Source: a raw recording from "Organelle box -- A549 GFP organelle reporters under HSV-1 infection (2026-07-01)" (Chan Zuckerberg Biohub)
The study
Live A549 human lung adenocarcinoma cells, each well carrying one GFP-tagged organelle marker, are left uninfected or given mCherry-tagged herpes simplex virus 1 (HSV-1) at MOI 3 and imaged every 3 h on a spinning-disk confocal.

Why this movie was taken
It is one of 16 fields from infected well B5; 9 uninfected fields come from well A5. The collection records organelle markers with and without virus; this field was not chosen for what it shows. Four panels of one field: top left, GFP-tagged G3BP1 (stress granule marker), a maximum projection that may not span the cells' whole depth; top right, label-free phase, one plane; bottom left, the virus's mCherry, which fills infected cells, one plane; bottom right, Hoechst (DNA), one plane. Seven frames, at 0, 3, 6, 9, 12, 15 and 18 h after virus was added; 0.351 µm per pixel. Cells can move, divide or detach unseen between frames. Contrast is fixed; fluorescence is shown with gamma 0.7 and the brightest parts can saturate. Bleaching, drift and focus are uncorrected. Fields of one well may overlap and are not independent replicates.

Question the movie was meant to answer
Do the G3BP1 signal, cell shape, DNA stain and viral mCherry change over 18 h after HSV-1 is added, and if so when and in which cells?

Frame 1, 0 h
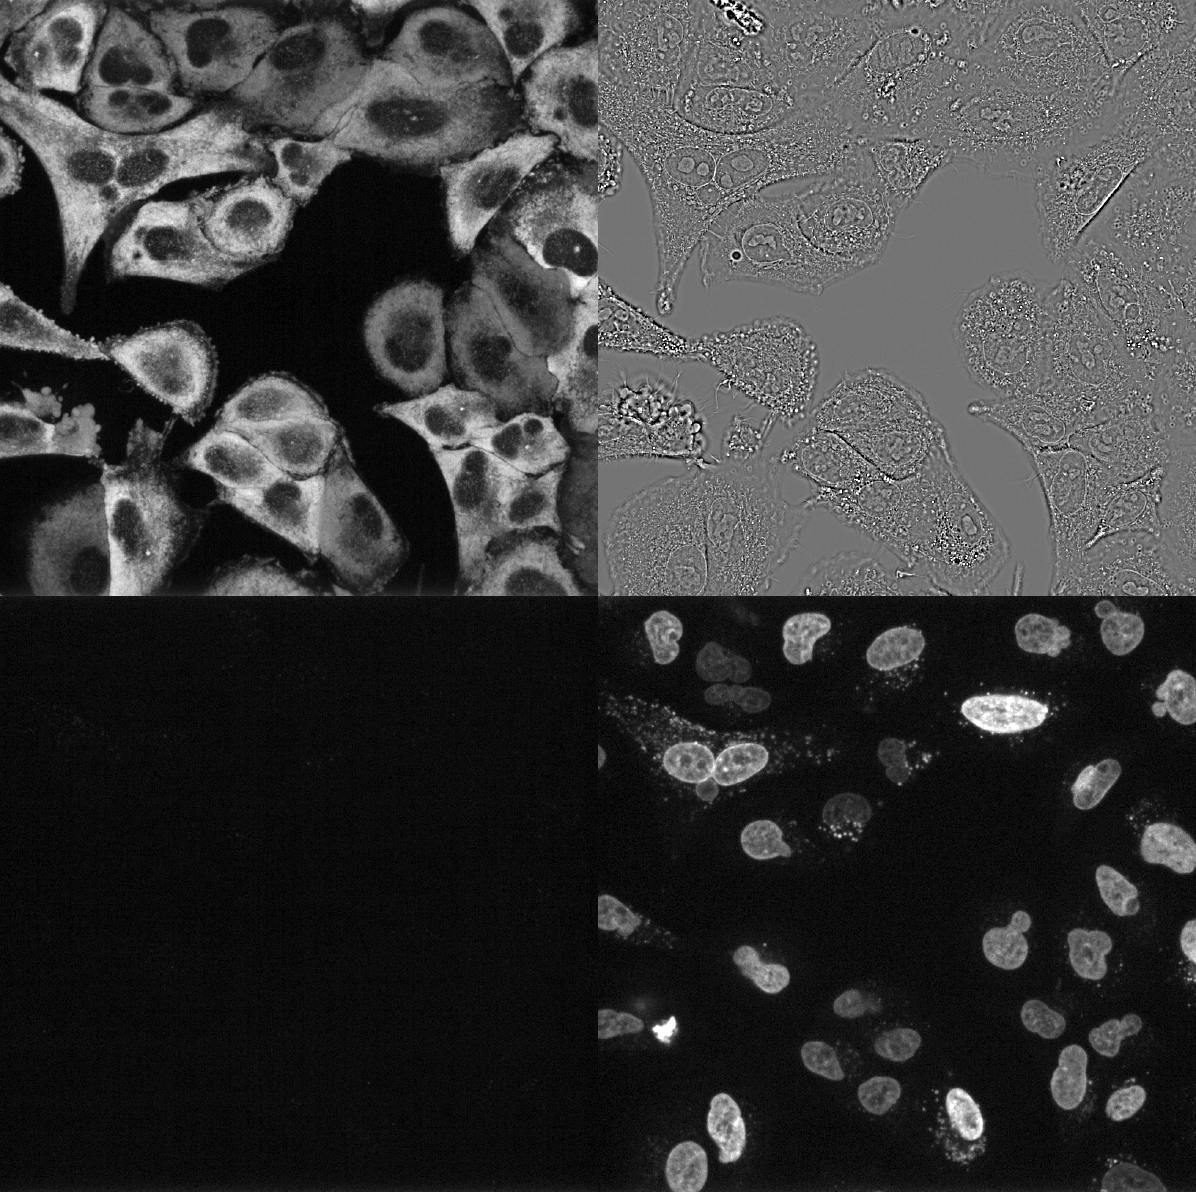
These A549 lung carcinoma cells are at baseline, with G3BP1 dispersed and no viral gene expression detectable. G3BP1 is an RNA-binding protein that normally circulates through the cytoplasm. When stress kinases such as PKR phosphorylate eIF2α and translation initiation stalls, released mRNA drives G3BP1 to condense into stress granules. HSV-1 replicates in the nucleus and makes double-stranded RNA that can activate PKR, but in other work its ICP34.5, Us11 and vhs proteins restrain that response. The experiment therefore asks whether infected cells form granules or keep G3BP1 dispersed as the virus takes over.

Here G3BP1 fills the cytoplasm and is largely excluded from nuclei, with only an isolated bright dot in a few cells, so there is no widespread stress granule response. Its level differs between neighbours, probably reflecting unequal expression of the tag or cell thickness. The cells are spread in adherent islands with open space to move into. Many nuclei are lobed or have small satellite bodies, and one cell has two large nuclei, irregularities that precede any viral effect and are common in carcinoma lines. One blebbing cell at the left edge lies beside compact, intensely Hoechst-stained DNA, probably from a dying cell. mCherry is at background, as expected before viral genes are expressed.

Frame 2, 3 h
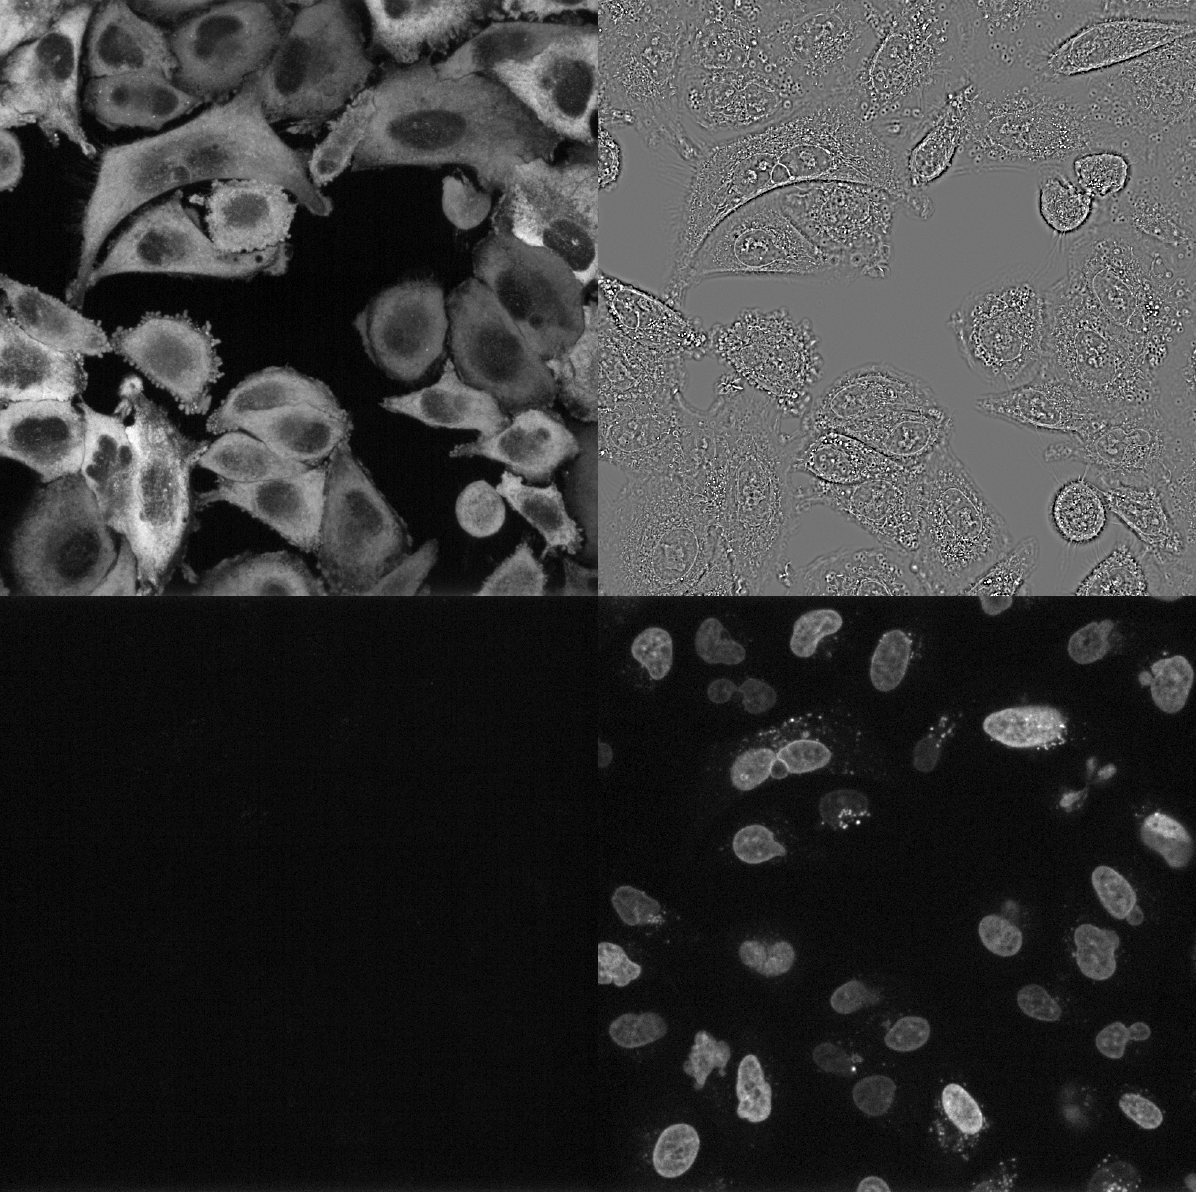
The cells are still moving and dividing, and mCherry stays at background, but G3BP1 is already changing. Its exclusion from nuclei is weakening: signal over the nucleus rises from about 0.3 to 0.5 of that in the surrounding cytoplasm, while uninfected fields show no such change. Some G3BP1 may be entering nuclei, as reported in HSV-1-infected Vero cells (PMC11998503), but thickening cells would also put more cytoplasm above the nucleus in a projection. Absence of mCherry does not exclude infection: in other work HSV-1 starts immediate-early transcription within hours, and a reporter must also be made and mature before it shows.

Beside the upper right island, where a wedge-shaped cell sat before, two small rounded cells adjoin and their Hoechst stain is split into separate compact masses, probably a late division. Another rounded cell lower down has blurred DNA, so it could be mitotic or loosening from the substrate. Spread cells now occupy the place of the blebbing cell, whose compact DNA is gone.

G3BP1 forms no widespread granules, so there is no sign of broad translation stress. It dims by about 10%, a change too small to interpret. Several cells have knobbly margins, perhaps small blebs or retracting edges, but uninfected cells show some too.

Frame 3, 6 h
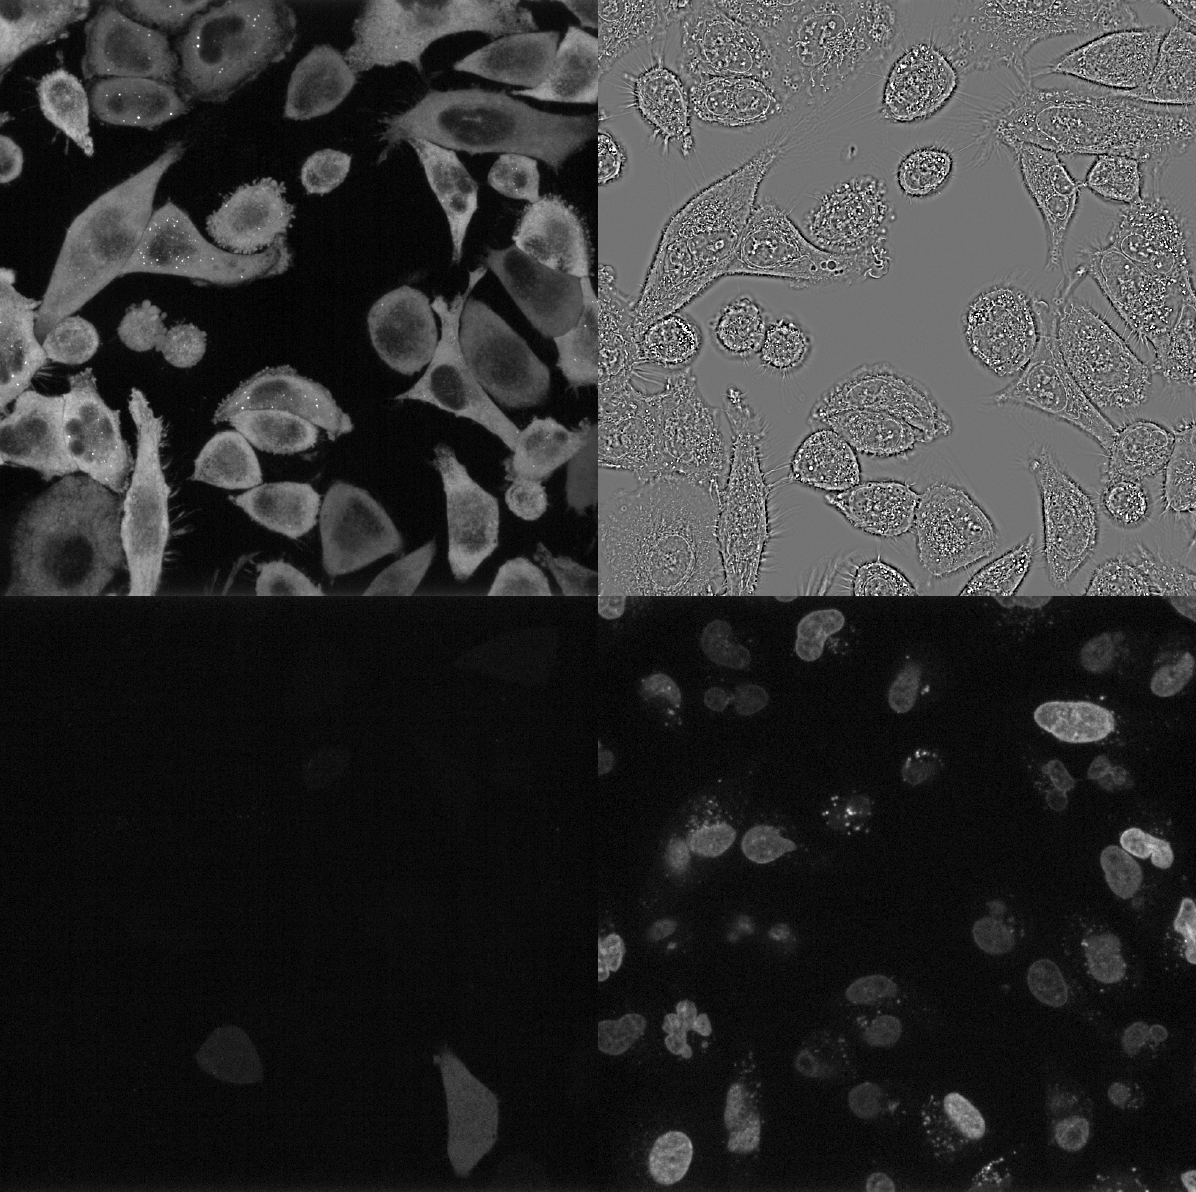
The first cells are now making detectable viral protein, while contraction and a mild G3BP1 response appear mainly in cells that still look dark. mCherry is clear in a compact cell of the lower central cluster and an elongated cell to its right, with only traces in a few more. In both, Hoechst already looks ring-like, perhaps the start of chromatin displacement, though one plane of a rounded cell cannot settle it. This staggered onset probably reflects differences in genome dose and timing of viral expression.

Small G3BP1 puncta have appeared in several mCherry-dark cells, including the upper left group and a triangular cell beside it, while the two clearly positive cells keep G3BP1 diffuse. The puncta are probably small stress granules, consistent with reduced translation initiation, but eIF2α was not measured. Viral suppression could explain the split; the punctate cells may be bystanders or infected below detection. Nuclei stand out less against the cytoplasm than at 3 h.

Many cells have contracted, opening gaps and leaving thin retraction fibres: cell cover falls from about 72% to 56% of the field, while uninfected fields keep spreading. Contraction therefore probably belongs to early infection, ahead of the reporter, rather than to general culture stress. Two joined, blebbing round cells on the left may be dividing or dying; their out-of-focus DNA does not decide.

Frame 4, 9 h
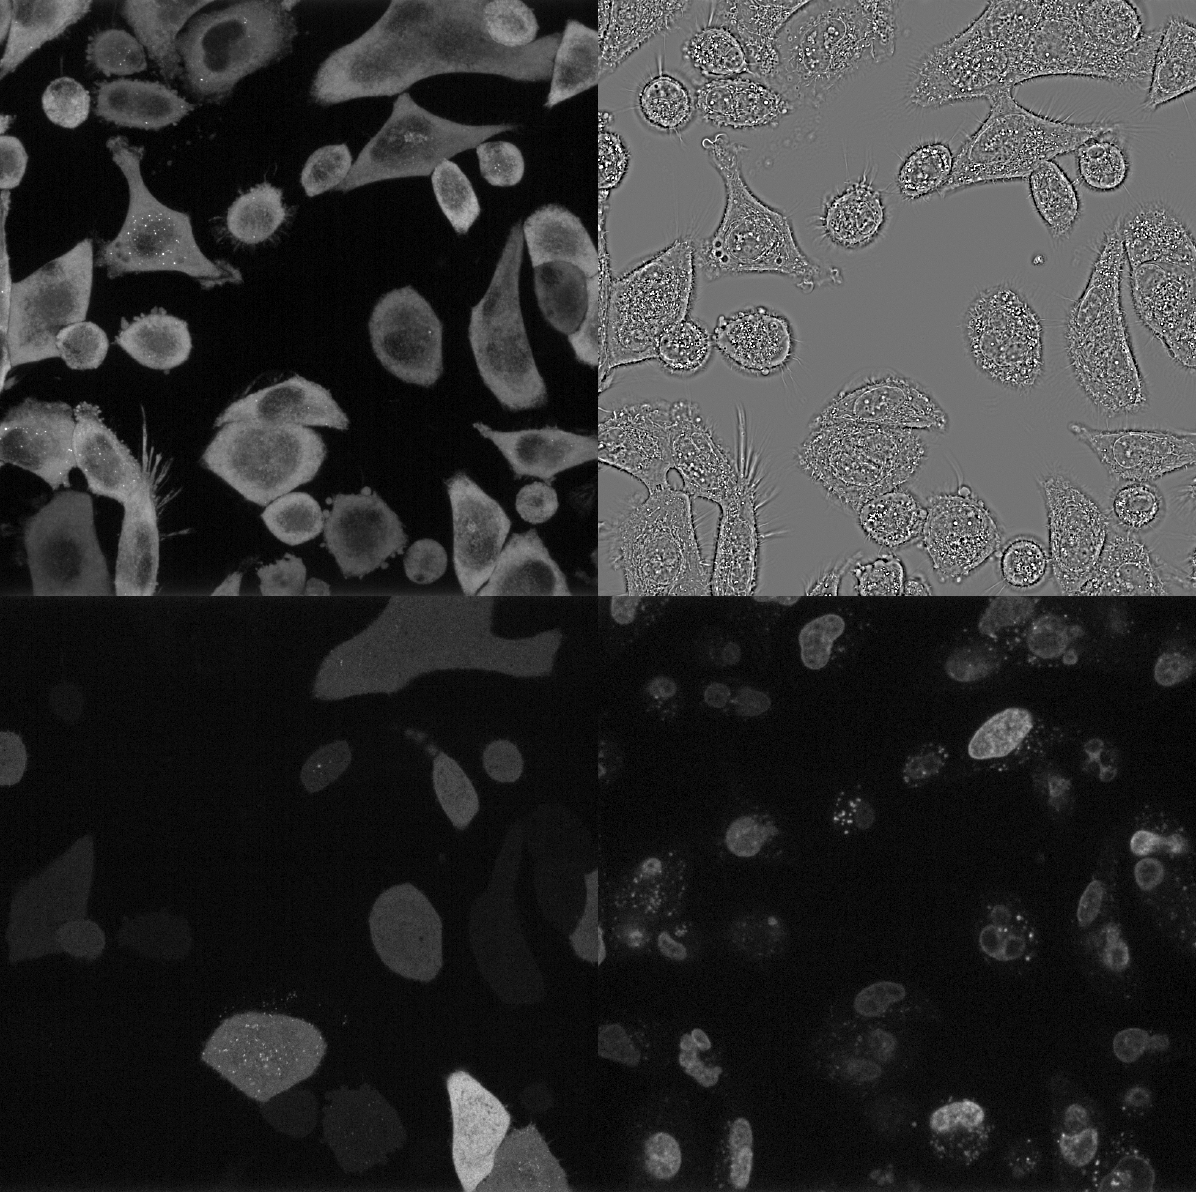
Viral gene expression is now spreading through the population: roughly 60% of nuclei lie in mCherry-positive cells, up from about 5%, at very unequal levels. The elongated cell that led at 6 h is now the brightest, while others are barely above background, so cells are probably still entering expression at different times. Nuclear takeover is visible too: in the positive oval cell at the centre right and a small round cell above it, Hoechst now outlines dim interiors. Uninfected nuclei stay evenly textured. In other work, expanding HSV-1 replication compartments push host chromatin to the nuclear edge (PMC6832731), the probable cause here.

G3BP1 has not condensed widely as viral protein rises. It stays mostly diffuse in strongly positive cells, while the clearest puncta persist in the mCherry-dark triangular cell and the lower left group. This fits viral restraint of the PKR–eIF2α response, but a few positive cells carry sparse puncta, the brightest elongated cell has gained a single ring-like G3BP1 cluster near its nucleus, and the dark upper left cells have fewer puncta than before.

More cells have rounded or detached along their margins, including some weakly positive ones. In the lower central cluster, one large positive cell with apparently two dim nuclei occupies the place of two neighbours. Fusion is possible, but so are spreading and an unseen departure.

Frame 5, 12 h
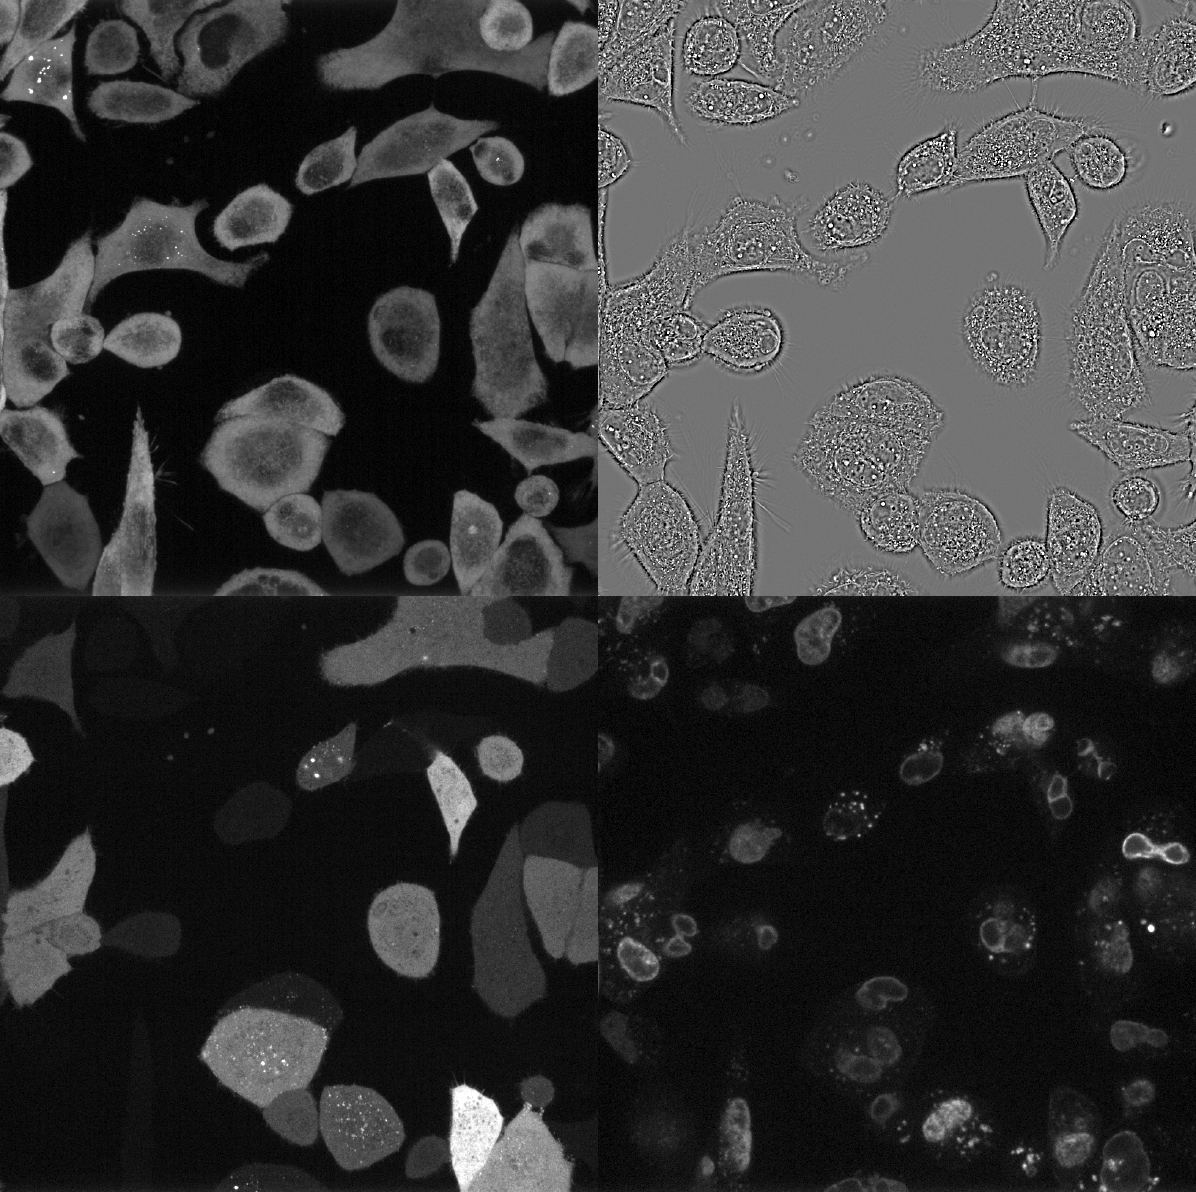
Infection is moving deeper into the viral programme, and more nuclei now show it. mCherry has risen sharply in most cells already positive at 9 h, and several formerly dark cells are faintly positive. The chromatin rims first clear at 9 h have spread: in the left-edge cluster, the dumbbell-shaped nucleus at the right and several others, Hoechst now forms a rim around a dim interior, while the mCherry-dark triangular cell keeps a more evenly stained nucleus. Expanding replication compartments remain the probable cause.

G3BP1 remains mostly diffuse even in bright cells, but the split is not absolute: a moderately positive cell at the upper left carries the coarsest granules yet. Viral control of translation stress may have been late or incomplete there; the cell's earlier state is unclear. The cluster in the brightest elongated cell has become one compact bright G3BP1 body, which could be a single granule or another protein assembly. The triangular cell keeps its puncta.

The blebbing lower central cell has smoothed while gaining mCherry, so that blebbing was not terminal. Bright mCherry dots in some cells may be lysosomal reporter or viral protein clusters.

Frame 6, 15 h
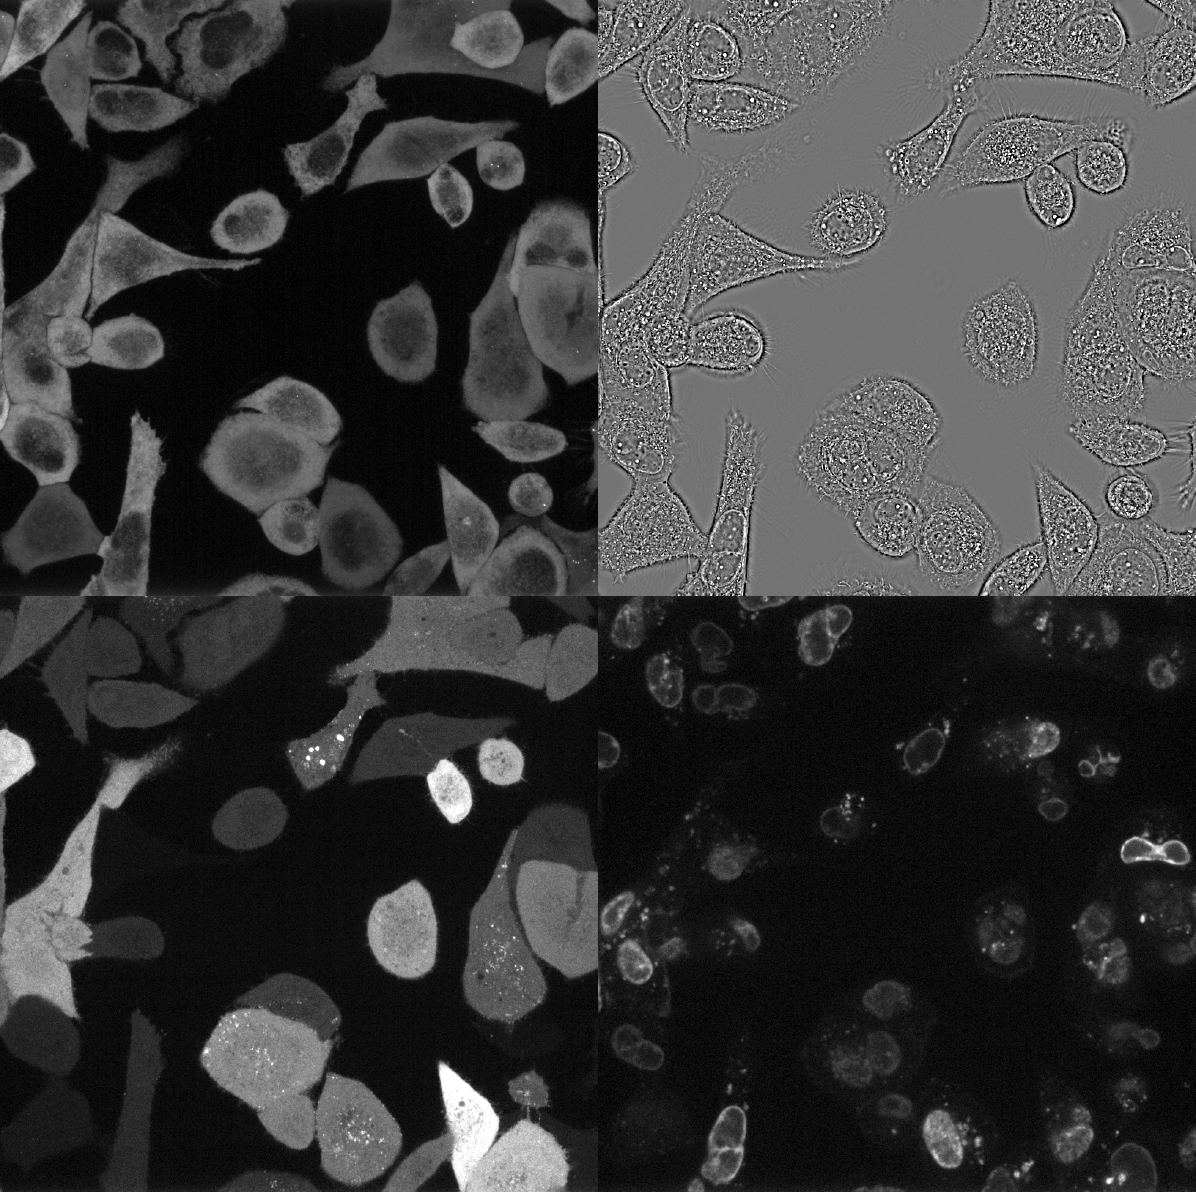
Viral expression has now reached nearly every cell, while the stress granule response has faded. The late-starting upper left group has become clearly mCherry-positive and the spike-shaped cell at the lower left weakly so, while early leaders remain brightest, as expected if cells are staggered through one programme.

The triangular cell has lost nearly all its G3BP1 puncta while its mCherry is just above background. A beginning infection could have dissolved them, but so could ordinary recovery from stress. The coarse granules at the upper left are also gone, although cells shifted there and that cell may have moved. Exceptions remain: the brightest elongated cell keeps its single compact G3BP1 body, and a weakly positive cell at the lower right edge shows a few bright puncta. Elsewhere G3BP1 is diffuse, and many nuclei are only slightly darker than the cytoplasm, unlike the sharply excluded nuclei of uninfected cells.

Chromatin rims now appear in more nuclei, including that of the spike-shaped cell, so nuclear reorganisation does not require high mCherry. The triangular cell's nucleus lacks a clear rim.

Infected cells remain intact and motile: one in the left cluster has extended a long protrusion, while the bright spindle-shaped cell has retracted into an oval. Bright mCherry dots have appeared in a tall, moderately positive cell at the right, probably in lysosomes or protein clusters.

